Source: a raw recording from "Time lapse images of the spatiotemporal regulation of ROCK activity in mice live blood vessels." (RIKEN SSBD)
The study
Subcutaneous arterioles of living mice were imaged by two-photon microscopy before and after focal laser ablation. Mice expressed a FRET biosensor for ROCK, ERK or PKA, or a smooth-muscle calcium sensor; some received fasudil, hexamethonium, atropine or PBS.

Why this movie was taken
It is one of several ROCK-sensor recordings from PBS-injected mice, the vehicle control for the drug groups. One optical plane; excitation 840 nm. Top: grey, total sensor fluorescence (structure, not activity); blue, second-harmonic signal of collagen or striated muscle (inferred). Bottom: FRET/CFP ratio relative to baseline, blue 0.8 through cyan, green 1.05 and yellow to red 1.3 (higher = more ROCK activity), dimmed where signal is weak, grey where a detector saturated. Channel identities are inferred. Field 145 x 36 µm; 39 frames, 5.01 s apart, 0 to 191 s. Frames 1-10 are baseline; 11-14 are black (no images). Ablation of a spot on the vessel fell in this pause (inferred; the ablation was not imaged); imaging resumes at frame 15 (70 s). The sensor is in many cell types. Ratios are uncalibrated, unreliable in burned tissue and flowing blood, and sensitive to focus shifts; no motion correction.

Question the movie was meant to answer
Do ROCK activity and the vessel's shape differ before and after focal laser injury in a vehicle-treated mouse, and if so where and when?

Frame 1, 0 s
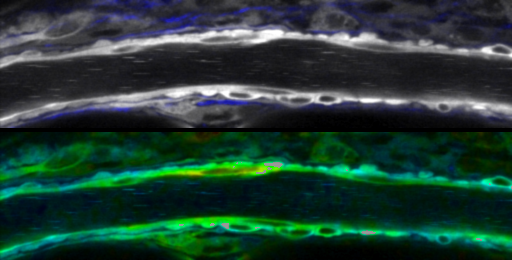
This arteriole is a tube of two working layers. A thin endothelium lines the blood, and smooth muscle cells wrap around it, so this lengthwise section cuts them crosswise as the row of bumps on the outer wall. The ROCK sensor fills the cytoplasm and leaves nuclei dark. The long, flat nuclei facing the lumen are probably endothelial, and the rounder ones farther out probably smooth muscle. Collagen runs alongside the vessel, and the smooth dark bodies beneath it may be fat cells.

In arterioles generally, calcium starts contraction by activating myosin. ROCK sustains it by inhibiting myosin phosphatase [PMC12650322], so small changes in muscle tone can strongly alter flow. Focal laser injury will test whether ROCK activity rises and the vessel narrows, near the wound or farther along, without drug treatment.

For now the vessel is intact and open, with a lumen about 12-15 µm wide and no local constriction. Short streaks along its axis suggest blood cells are flowing. Sensor ratios lie mostly near baseline: the inner lining reads slightly above the muscle bumps, and one elongated, probably endothelial, cell in the upper wall reads about a tenth higher. With an uncalibrated ratio, and saturated pixels beside that cell, these differences may not reflect true ROCK activity.

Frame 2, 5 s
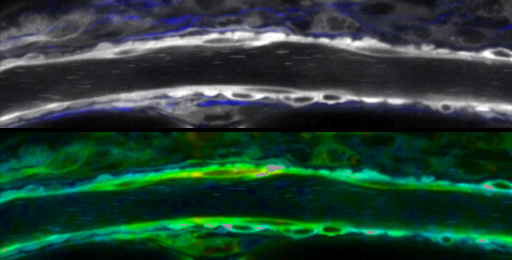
The arteriole is briefly squeezed by its surroundings rather than changing tone. Its upper wall, together with cells in the tissue above it, sits roughly 0.5-1 µm closer to the lower wall, which hardly moves across the vessel. The lumen is therefore about 1 µm narrower along most of its length. Both walls also slide along the vessel by about 0.5-1 µm, carrying the same nuclei and muscle bumps with them. Muscle contraction alone would not be expected to carry the tissue above along so closely or to act on one side only, so a movement such as breathing is more likely. Streaks still run along the axis, consistent with ongoing flow.

The ROCK pattern persists: the lining reads slightly above the muscle bumps, and the elongated cell in the upper wall remains the highest. Its persistence argues against single-frame noise, but not against a fixed optical or detector bias, since saturated pixels still lie beside it. The small ratio shifts elsewhere are no larger than this movement and flicker could produce. They set a floor for the injury test: a convincing response must exceed them and last.

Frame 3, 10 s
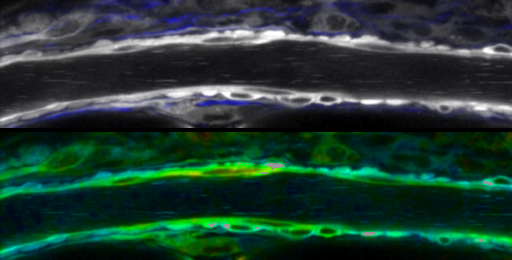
The arteriole is still at rest, and its lumen has returned to the width it had at 0 s after the brief narrowing at 5 s. The upper wall sits back outward by about 0.5-1 µm and the cells above it retreat partly too, while the lower wall barely moves. A passing tissue movement explains this without any muscle relaxation, although a small change of section or of blood pressure would look similar. Single-frame diameter changes of about 1 µm after injury should therefore be read cautiously.

The ROCK sensor shows no matching change: the lining still reads above the muscle bumps, and the elongated upper-wall cell remains highest. Streaks in the lumen, clearer now toward one end, remain consistent with flowing blood, though they do not measure its speed.

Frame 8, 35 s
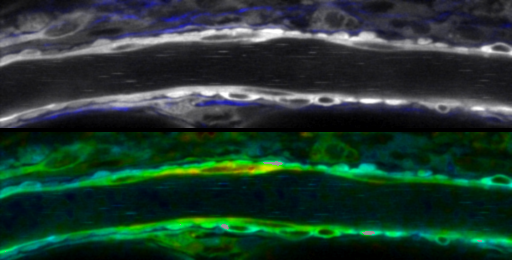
The arteriole keeps a steady resting tone over these 25 s. The lumen remains about 12-15 µm wide, varying by about 1 µm or less, with no local narrowing. The muscle bumps and nuclei also keep their places along both walls. Steady width suggests that muscle contraction and blood pressure are in balance. Rhythmic vasomotion is common in ear arterioles of conscious mice but rare under anaesthesia [PMC4188025]; none is evident here, though the window is short and the mouse's state is not recorded.

ROCK readings keep their pattern but creep upward. The elongated upper-wall cell and adjoining lining stay highest, and the lining along much of the vessel now reads about 2-3% above its level at 0 s, while the far lower wall hardly changes. Imaging itself or slow sensor drift could cause so small a rise, as could endothelial signalling. Saturated patches change size without altering the overall pattern. Streaks still suggest flowing blood, so the injury will be tested against a vessel that is open and steady, but with a slowly rising ratio baseline.

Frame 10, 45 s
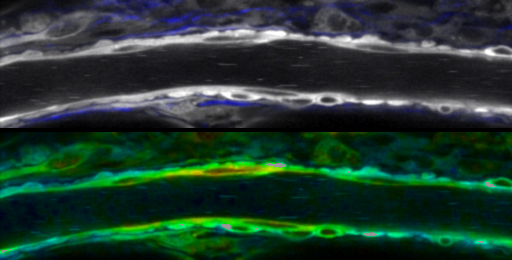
The arteriole reaches the end of its baseline still in steady tone. At 40 s the lumen is narrower by up to about 1-2 µm, mostly toward one end, but it has recovered by 45 s, so this is another brief displacement and no lasting constriction. The walls and their nuclei also drift along the vessel by up to about 1 µm. The lumen remains about 12-15 µm wide, and shifting streaks are still consistent with flowing blood.

ROCK readings have crept up through the baseline, by about 3-5% in much of the lining since 0 s, without a sudden rise or a spreading front. The lining still exceeds the smooth muscle bumps, and the elongated upper-wall cell stays highest. Some of its warmest signal now overlies its nucleus, and dim nuclei in the lower wall and in a cell outside the vessel also read warm. Because the sensor is largely excluded from nuclei, stray light or noise could bias those ratios, which weakens a ROCK interpretation there. The cytoplasm of the wall cells, allowing for this slow drift, is the safer reference for judging injury.

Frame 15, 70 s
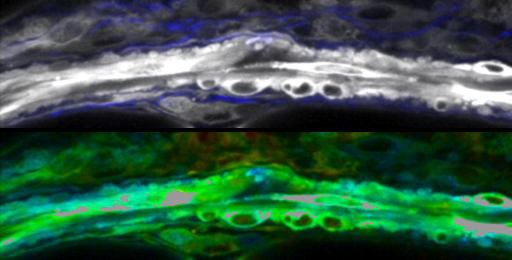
The arteriole has constricted strongly across the pause. Its clear lumen, 12-15 µm wide before, is now at most a dim slit a few micrometres across, and away from the presumed wound its outer width has fallen by about 30%. Smooth muscle is probably shortening around the tube, which thickens the wall and crowds the lining inward; lower-wall cells now bulge as rounded profiles. The upper wall has moved much farther than the lower one, by about 5 µm against 1 µm far from the wound. A section shifted off the midline could exaggerate the closure. Flow streaks are no longer evident, so flow may be reduced or stopped.

The likely wound is a dim gap in the upper wall beneath a bright, collagen-side spot, where the outer contour stays bowed outward. Narrowing extends to both sides, so the response is not confined to damaged cells.

Wall ROCK readings do not rise with it: cytoplasm sits near or below baseline and the warm elongated cell, which lay at the wound, can no longer be made out. Saturation hides the brightest wall. The dim tissue just outside the wound, however, already reads about a tenth higher, while tissue farther along has changed little. Injury may have signalled to these cells, but weak signal and stray light from burned tissue could do the same. Calcium may have started the contraction, but neither it nor the onset was imaged.

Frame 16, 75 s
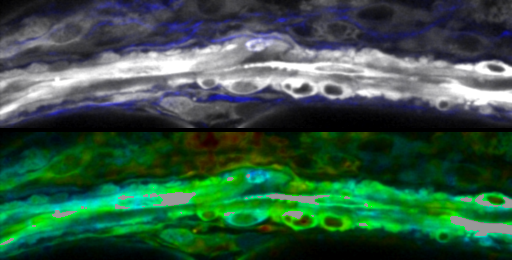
The arteriole stays constricted, with the lumen still a thin slit and no re-opening along either wall. The lining beneath the wound now has a scalloped lumen-facing edge. Lining is known to buckle when contracting muscle shortens its circumference, though these ridges could also be cell edges brought in by a small focus change.

One lower-wall cell opposite the wound is losing the barrier around its nucleus: sensor signal inside the nucleus has risen by about half in 5 s, leaving only a faint outline, and its ratio has fallen from warm to about baseline. The neighbouring wall nuclei stay fully dark, which argues against a section shift and favours a leaky nuclear envelope in a damaged cell.

At the wound, the bright spot has become a rounded, low-ratio body and the dim gap looks smaller, perhaps through displaced or swollen tissue. A faint warm patch appears at its shoulder, and the muscle cells with the paired nuclei across the lumen read about 2-3% higher than at 70 s. Dim tissue outside the wound also warms further. Farther along, wall ROCK readings show no rise, so the widespread constriction still lacks an equally widespread ROCK increase.

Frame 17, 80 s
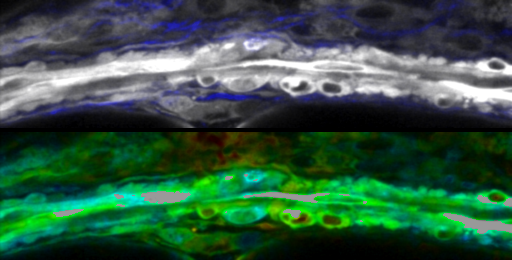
The arteriole remains constricted, while the whole vessel and the collagen beside it shift together by about half a micrometre. The scalloped lining beneath the wound now reads as a smooth, continuous band, and far along the lower wall a small cell's nucleus blurs. A slight focus or tissue shift explains both, so the scallops are weak evidence for buckling. The lumen is a little clearer as a dim slit toward both ends, but the outer walls have not moved apart, so this is not convincing relaxation.

The lower-wall cell opposite the wound keeps filling its nucleus: the signal inside climbs again and the outline is fading, while neighbouring nuclei stay dark. A continuing rise in one cell alone is better explained by leakage through a failing nuclear envelope than by the shifted section. At the wound, the dim gap has largely filled with sensor-bearing tissue, either swollen or newly in section.

Wall ROCK readings far from the wound stay near or below baseline. Close to it they are climbing slightly: the shoulder patch persists, and the cells with the paired nuclei and a smaller cell on the other side of the damaged one read about 4-5% above their 70 s level. A local ROCK rise is possible, but it remains within the range a changed section could produce and does not match the full extent of the constriction.

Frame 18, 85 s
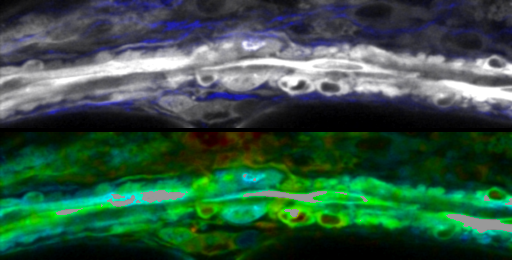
The arteriole holds its constriction: the lumen is still a thin slit, and at the far end both walls shift the same way by up to about half a micrometre, which is mostly passive tissue movement. The section has changed slightly again. The small lower-wall cell there shows a different slice of its nucleus, and the cell outside the vessel opposite the wound shows its dark nucleus more clearly. The lower-wall cell opposite the wound has now almost lost its nuclear outline. Its nucleus has filled steadily since 70 s while every other wall nucleus in view stayed dark, so lasting damage is likely.

At the wound, the sensor-bearing tissue around the bright spot looks smoother and more uniform, and its low ratio now extends toward the shoulder, where the warm patch has shrunk. Damaged cells may be swelling or mixing their contents, but burned tissue and the shifted section make this poor evidence for falling ROCK activity. The cells flanking the damaged one keep their slightly raised ratio, whereas wall cytoplasm farther away stays near or slightly below baseline. Any ROCK response in the wall is therefore local and small at this stage, while the constriction is widespread.

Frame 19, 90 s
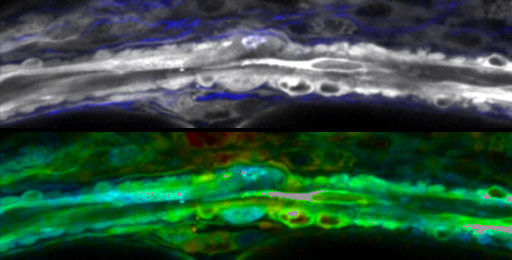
The arteriole is beginning to reopen. On both sides of the wound the opposite walls have separated by about 0.9-1 µm in 5 s, while collagen beneath the lower wall stays put, so passive sliding does not explain it. Smooth muscle is probably starting to ease, or returning pressure is stretching the wall. On the side where the clearing is greatest, a bright strip along the lumen has also gone. The lining has dimmed and lost much of its saturation, so the section has probably moved nearer the midline and exaggerates the clearing. The lumen remains far narrower than before injury, and it is thinnest beneath the wound.

ROCK ratios in the newly unsaturated lining to one side are below baseline, so strong activation is not present there now, although earlier activation cannot be ruled out. The lining cell that crosses the lumen beneath the wound is still saturated along part of its length and its readable part is warming. Cells opposite the wound, either side of the damaged one, keep a modestly raised ratio for a third or fourth frame. The damaged lower-wall cell still has no dark nucleus, and its own ratio has slipped below baseline.

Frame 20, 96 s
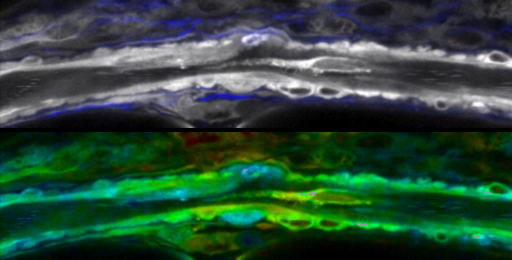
The arteriole is now reopening on both sides of the wound, and blood is probably moving again. Far from the wound, the upper and lower walls have moved apart by about 1.5-2 µm in total, while nearby collagen barely moves. Passive sliding cannot explain that, though a section nearer the midline may exaggerate it. Short streaks, absent since injury, reappear in the wider lumen. Smooth muscle is probably relaxing while returning pressure pushes the wall out. Beneath the wound the lumen is still a narrow slit, so recovery is uneven.

ROCK ratios do not fall with the widening. The lining cell that crosses the lumen beneath the wound, now largely unsaturated, reads about a tenth above baseline. It is not the warm elongated cell of the baseline, whose nucleus lay some 30 µm away on the other side of the wound; this cell was out of the section before injury, so it has no earlier value for comparison. Its readable part has warmed steadily since 70 s, which makes local activation possible, although saturation had hidden much of it. The lower-wall lining opposite reads warm too, but only 0-3% above its late baseline. The damaged cell without a dark nucleus stays low.

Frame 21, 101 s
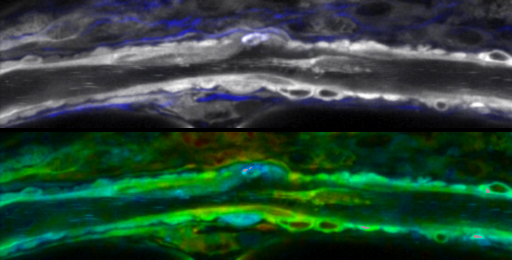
The arteriole keeps reopening, and the lumen now widens beneath the wound too, where it was still a slit 5 s ago. The lower lining there has drawn back by about 1 µm, and short streaks now run through this stretch, so blood is probably passing the injury again. Walls farther along separate by only about 0.6-0.7 µm in total, so much of the added clearing at the wound could come from a section nearer the midline. The lining cell crossing the lumen supports this: it dims and breaks up as if leaving the plane, though a damaged cell fragmenting would look similar. Relaxing muscle and returning pressure remain the likely drivers of the overall reopening.

That cell's saturation has gone and its ratio stays warm. Because it was not in the section before injury, neither its old pattern nor new activation can be read from this alone. The lower lining opposite the wound and a small patch at its shoulder also stay warm, making a small local ROCK rise more plausible. The damaged lower-wall cell, with no dark nucleus, remains low.

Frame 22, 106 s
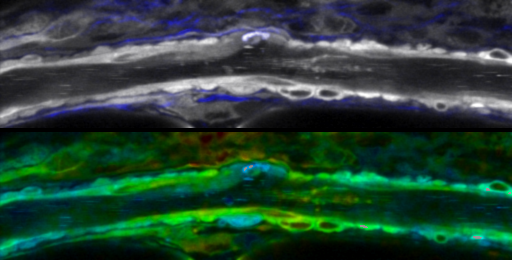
The arteriole's lumen is now open along the whole field, though still somewhat narrower than before injury, most clearly on one side of the wound. Blood probably reaches the damaged wall itself, since short streaks appear in the dim recess directly under the bright spot. A small, faint body in the lumen nearby could be a blood cell or platelet clump, but one frame cannot show whether it is attached.

The walls keep separating at a steady pace, by about 0.5-0.8 µm in 5 s, consistent with continuing muscle relaxation and returning pressure. A changed section adds to the clearing: the lining cell that crossed the lumen has faded to faint speckles.

The lower lining opposite the wound stays warm despite the shift, modestly supporting a small local ROCK rise there. The shoulder patch has cooled slightly but remains above its level at 70 s. The damaged lower-wall cell remains low, and the crossing cell's remnants, now mixed with blood, are no longer a usable reading.

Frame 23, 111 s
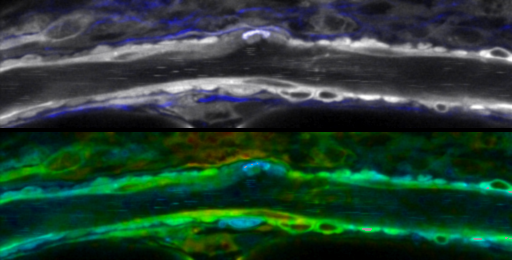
The arteriole stays open along the whole field and continues to reopen at an undiminished pace: the opposite walls separate by a further 0.5-0.8 µm, as in each of the two preceding intervals. Muscle is probably still giving up its injury-induced contraction while pressure pushes the wall out. The last remnants of the lining cell that crossed the lumen have almost vanished, mostly through a further shift of section toward the midline.

Streaks run through the lumen and still enter the recess beneath the wound, consistent with flow past the damaged wall. The small body seen there at 106 s is gone, so it was probably passing or left the plane. No plug is seen growing, though unlabelled platelets could be missed.

The lower lining opposite the wound stays warm for a fourth frame, keeping a small local ROCK rise plausible. A long, flat, probably endothelial nucleus is now clearer there, however, and its warmest ratio is dim and unreliable; the surrounding cytoplasm is better evidence. The damaged-looking cell just outside it remains low.

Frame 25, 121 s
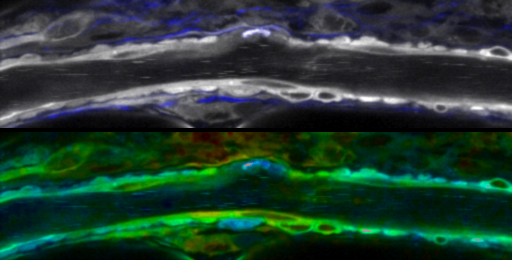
The arteriole is still dilating, but more slowly. Over these 10 s the opposite walls separate by about half a micrometre in total, against roughly 0.5-0.8 µm every 5 s before, so the fast phase of reopening has ended. On the side of the wound where the paired lower-wall nuclei lie, the lumen is back to about 11-13 µm, just short of its baseline. On the other side it is about 9-11 µm and the upper wall looks thicker. Muscle there may be holding more contraction, although a section passing obliquely through that wall would look similar. Streaks still run along the whole lumen, with a few in the recess under the wound and no visible plug, consistent with continuing flow.

The lower lining opposite the wound stays modestly warm in its cytoplasm, while the red tint over its nucleus fades, supporting the view that the nuclear reading was unreliable. A small local ROCK rise remains possible but is not spreading along the wall. The damaged-looking cell outside it reads lower still, and the wound's low ratio remains uninterpretable in burned tissue.

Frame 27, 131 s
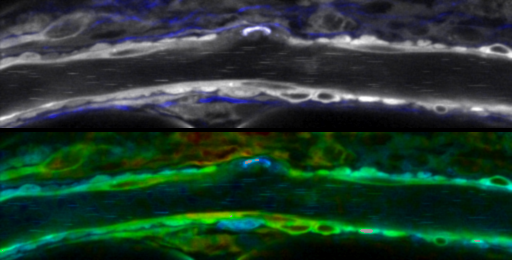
The arteriole is still slowly dilating. Toward the end beyond the paired lower-wall nuclei, nuclei of opposite walls separate by about 1 µm, in two similar steps over 10 s, bringing the lumen to its baseline width. On the other side, the lumen widens to roughly 10-11 µm as the hazy inner part of the upper wall clears. Smooth muscle there is probably easing too, which weakens the idea of held contraction. The flat nucleus in the lower lining changes shape, however, so a shifted section contributes.

The damaged wall bows about half a micrometre farther out, and streaks now run deeper into the recess under the bright spot. Blood probably washes this thinned, perhaps weakened wall, and no plug is visible.

ROCK readings neither rise nor fall consistently with dilation. The lower lining opposite the wound stays modestly warm without spreading, and the damaged-looking cell outside it stays low. The low-ratio halo shrinks as dim wound tissue fades from view, so it does not show recovering ROCK activity.

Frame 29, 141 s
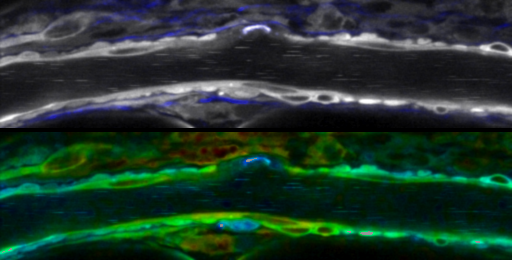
The arteriole is still dilating, somewhat more slowly and along its whole length. Opposite walls separate by another 0.5-0.8 µm over these 10 s, in small steps, while the nearby collagen barely moves. The lumen now matches or slightly exceeds its baseline width beyond the paired lower-wall nuclei, and reaches about 10-12 µm on the other side. The lower wall looks thinner and the paired nuclei flatter, as expected if relaxing muscle lets pressure stretch the wall against its surroundings, although a slightly different section could also flatten them.

The wound moves outward by a similar amount, and streaks reach farther into its clearer recess. The injured wall is probably yielding with the rest of the vessel, with no visible plug.

ROCK readings still show no consistent change with dilation. The lower lining opposite the wound remains modestly warm, and the small patch at the wound's shoulder warms again for two frames, too small and too close to damaged tissue to call activation. The damaged-looking cell stays low; a saturated speck at its edge is not a usable reading.

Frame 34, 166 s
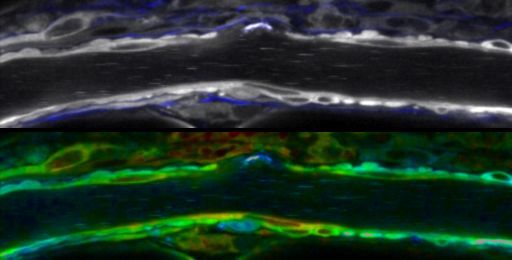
The arteriole continues its slow dilation past its resting width. Over these 25 s, opposite walls separate by about another 1-1.5 µm in small steps, mostly through outward movement of the upper wall. Beyond the paired lower-wall nuclei, the lumen now reaches about 14.5-16 µm where it was 12-13 µm at rest. On the other side it is 11-12 µm near the wound, still just short of rest, but about 13-14 µm toward the far end, slightly above it. The paired nuclei and the small nucleus farther along look flatter, as expected if relaxing muscle lets pressure stretch the wall, though a section shift could contribute. This may be a rebound after constriction, driven by low tone, returning pressure or a dilator signal; none was measured.

The wound moves outward with the wall, and streaks continue past it without a visible plug.

Dilation brings no fall in ROCK readings. The lining opposite the wound has instead warmed by a further 3-5%, more than the far lower wall on the paired-nuclei side, and dim cells outside the vessel beside the wound warm as well. Wall thinning, drift and a changed section could explain part of this, and new saturation hides the far lower wall. The damaged-looking cell stays low.

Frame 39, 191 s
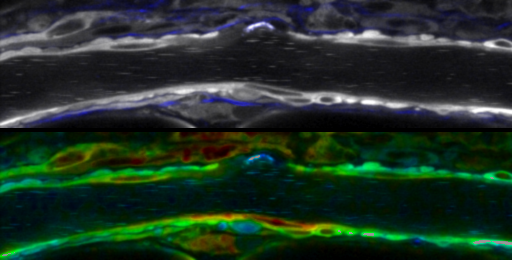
The arteriole's dilation is slowing further but has barely reached a plateau. Over these 25 s the opposite walls separate by another 0.5-0.9 µm, less than in the previous 25 s, while both walls also drift together along the vessel by up to about 1 µm. Far from the wound on the side with the paired nuclei, the lumen ends about a quarter wider than at rest; close to the wound on the other side it is about its resting width. Relaxing muscle and blood pressure are probably nearing a new balance. Streaks pass the wound and enter its recess, consistent with continuing flow; no plug is visible.

The lining opposite the wound reads warmer along its lumen-facing edge, on both sides of the flat nucleus, now about 12% above its late baseline against 0-5% in most other lining. This strengthens the case for a late, local endothelial ROCK rise. Cells outside the vessel and a flat upper-wall nucleus also warm, so sensor drift, low signal or a changed section contribute. The damaged-looking cell stays low.

In this vehicle-treated vessel, then, injury was followed by widespread but transient constriction, without an equally widespread ROCK rise; raised readings gathered around the wound and outlasted the constriction. An early response during the pause would have been missed, and one recording cannot exclude ROCK's involvement.

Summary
In arterioles, smooth muscle sets lumen width against blood pressure. ROCK generally sustains contraction by restraining myosin phosphatase [PMC12650322], while endothelium lines the blood and can modify tone. From 0 to 45 s this vessel held steady tone, with a lumen of about 12-15 µm, brief displacements of about 1 µm and streaks consistent with flow; lining ratios crept up by 3-5% in places. By 70 s, after the unimaged ablation, it had constricted on both sides of the presumed wound to a slit a few micrometres wide at most, its outer width down about 30%, with no evident flow streaks. Smooth muscle probably contracted well beyond the damaged cells, although an off-midline section may exaggerate the closure.

The walls began to separate by 90 s, parted fastest at 96 s, when streaks returned, and the lumen was open throughout by 106 s. Slower dilation from about 116 s continued almost to 191 s. It ended about a quarter above rest far from the wound on one side, and near resting width beside the wound on the other. Muscle relaxation and returning pressure probably drove this. Wall ROCK readings far from the wound showed no rise during constriction and no fall during dilation.

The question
The movie answers partly. Shape clearly differs: 45 s against 70 s shows widespread constriction, and 90-191 s shows recovery and overshoot. The wound remains bowed outward.

ROCK is less certain. At 70 s readable wall cytoplasm lies near or below baseline. From 75 to 96 s, cells around the wound warm by several percent: those flanking a damaged lower-wall cell, and a lining cell crossing beneath the wound. The lower lining opposite is 0-3% above its late baseline at 96 s and about 12% above it by 191 s, after constriction had eased. Section changes, saturation, drift, the uncalibrated ratio and the missed 50-65 s interval limit this. In two of the other vehicle recordings, the ratio rises more broadly in the constricted wall, so a weak wall response is not typical of the group. Without an unablated control, none establishes what ROCK caused.

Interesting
1. One lower-wall cell opposite the wound has a dark nucleus at 70 s that fills steadily over about 25 s while neighbouring nuclei stay dark. Its ratio then falls to about 0.88. Delayed nuclear-envelope failure or cell death is likely; low-ratio wall beside the wound also appears in another vehicle recording. Confidence is high that the cell changed, moderate for the mechanism. A nuclear marker and a membrane-impermeant dye would test it.

2. By 191 s the injured upper wall has a gap in sensor signal roughly 20 µm long, with streaks entering its recess and no visible plug. The warm elongated lining cell of the baseline lay partly here and is no longer identifiable. Collagen may be supporting a thinned wall. Confidence in the signal gap is high; actual cell loss and the absence of a plug are less certain. Platelet labelling, a plasma tracer and later histology would help.

3. Dim tissue outside the vessel within about 25 µm of the wound reads 10-20% higher from 70 s onward and the change later extends along one side, while tissue farther off changes by only a few percent. That gradient argues against uniform drift, so injury signals may reach several cell types. Warming outside the vessel also occurs in a fasudil-treated recording, so it may not be ROCK. Sham ablation and a ROCK-insensitive sensor with volumetric imaging would separate these.

